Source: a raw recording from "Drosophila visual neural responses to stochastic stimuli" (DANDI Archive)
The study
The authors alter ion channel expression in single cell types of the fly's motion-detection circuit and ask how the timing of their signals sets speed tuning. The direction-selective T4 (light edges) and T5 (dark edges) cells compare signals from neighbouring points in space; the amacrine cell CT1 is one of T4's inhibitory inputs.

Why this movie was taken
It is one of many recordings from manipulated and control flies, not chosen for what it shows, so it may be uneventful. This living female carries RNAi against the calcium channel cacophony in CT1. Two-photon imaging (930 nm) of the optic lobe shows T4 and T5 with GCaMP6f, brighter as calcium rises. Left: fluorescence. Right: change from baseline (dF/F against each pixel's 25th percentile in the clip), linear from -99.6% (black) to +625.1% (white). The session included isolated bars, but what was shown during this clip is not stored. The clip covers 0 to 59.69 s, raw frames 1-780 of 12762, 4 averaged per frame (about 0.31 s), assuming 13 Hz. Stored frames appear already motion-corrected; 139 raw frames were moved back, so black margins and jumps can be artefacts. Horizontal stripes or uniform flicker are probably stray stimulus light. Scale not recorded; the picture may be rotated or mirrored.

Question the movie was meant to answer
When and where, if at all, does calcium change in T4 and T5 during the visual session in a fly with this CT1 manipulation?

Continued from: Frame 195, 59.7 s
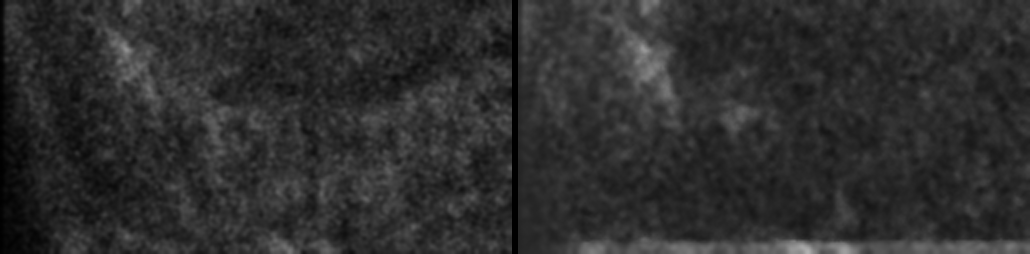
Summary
T4 and T5 compare light-edge or dark-edge signals from neighbouring points, and their calcium rises when excitation and inhibition arrive in the order set by motion in a preferred direction. Cacophony knockdown in CT1 should weaken one inhibitory input to T4. In this fly, T4/T5 neurites stayed near baseline until about 9 s, apart from a diffuse brightening in the first two to three seconds. Local clusters then brightened at 9.5–11 s, followed by four waves of activity along the probable lobula plate bands. Two ran outward, from the inner end to the field edge, at 12.0–14.2 and 24.3–26.8 s, led by the lower band. Two ran inward at 32.9–35.1 and 45.2–47.4 s, almost entirely on the upper band. Each crossed the field in roughly two seconds. In the first and third waves a curved strip at the tissue edge, probably a dendritic layer, was swept too, in opposite directions. A weaker response at 57.8–59.7 s resembled the one at 9.5–11.7 s. The resting tissue kept its place to within small shifts, so the jumping black margins are mainly an effect of frame alignment.

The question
The movie largely answers when and where. Calcium rises in brief, local groups of T4/T5 neurites that are recruited in retinotopic order, as a moving edge or bar would recruit them. Five other flies imaged with the same protocol, three of them genetic controls, brighten at nearly the same times. All five sweep outward in the first two waves, and four sweep inward in the third. The responses are therefore very probably visual, although the stimulus is not stored. No sustained calcium rise is clear: the slow excess over the whole field at 14–22 and 36–48 s is much the same in dark and bright tissue and is probably mostly stray stimulus light, though a small broad calcium elevation cannot be excluded. The movie cannot separate T4 from T5, name the layers, or show what CT1 knockdown changed; control flies respond in a similar pattern, and one clip per fly is too little to compare size or timing.

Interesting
1. Opposite waves use different bands. The lower band leads both outward waves, while in the inward waves the upper band is several times brighter than the lower. This is what lobula plate layers with opposite direction preference would show. Confidence is moderate to high for the pattern, moderate for its meaning, because the upper band also responds in the second outward wave. Gratings in four directions with a layer marker and separate T4 and T5 driver lines would test it.

2. Dendritic layer, straight fibres and terminals light together as a wave passes. A thin fibre that brightens at 24.0 and 47.1 s is faintly visible at rest, so it is probably an axon or bundle reporting calcium. Confidence is moderate. Sparse labelling would link each dendrite to its terminal and show the delay between them, which is where altered CT1 timing might appear.

3. The upper band's outer end fades over about two to three seconds after 27.4 s, and small hook-shaped clusters brighten at 38.2–39.4 s, after the wave has passed. Activity may linger, or the stimulus may have a later phase, since some other flies show a similar second rise. Confidence is low. Decay after timed bars could be compared in many control and knockdown flies.

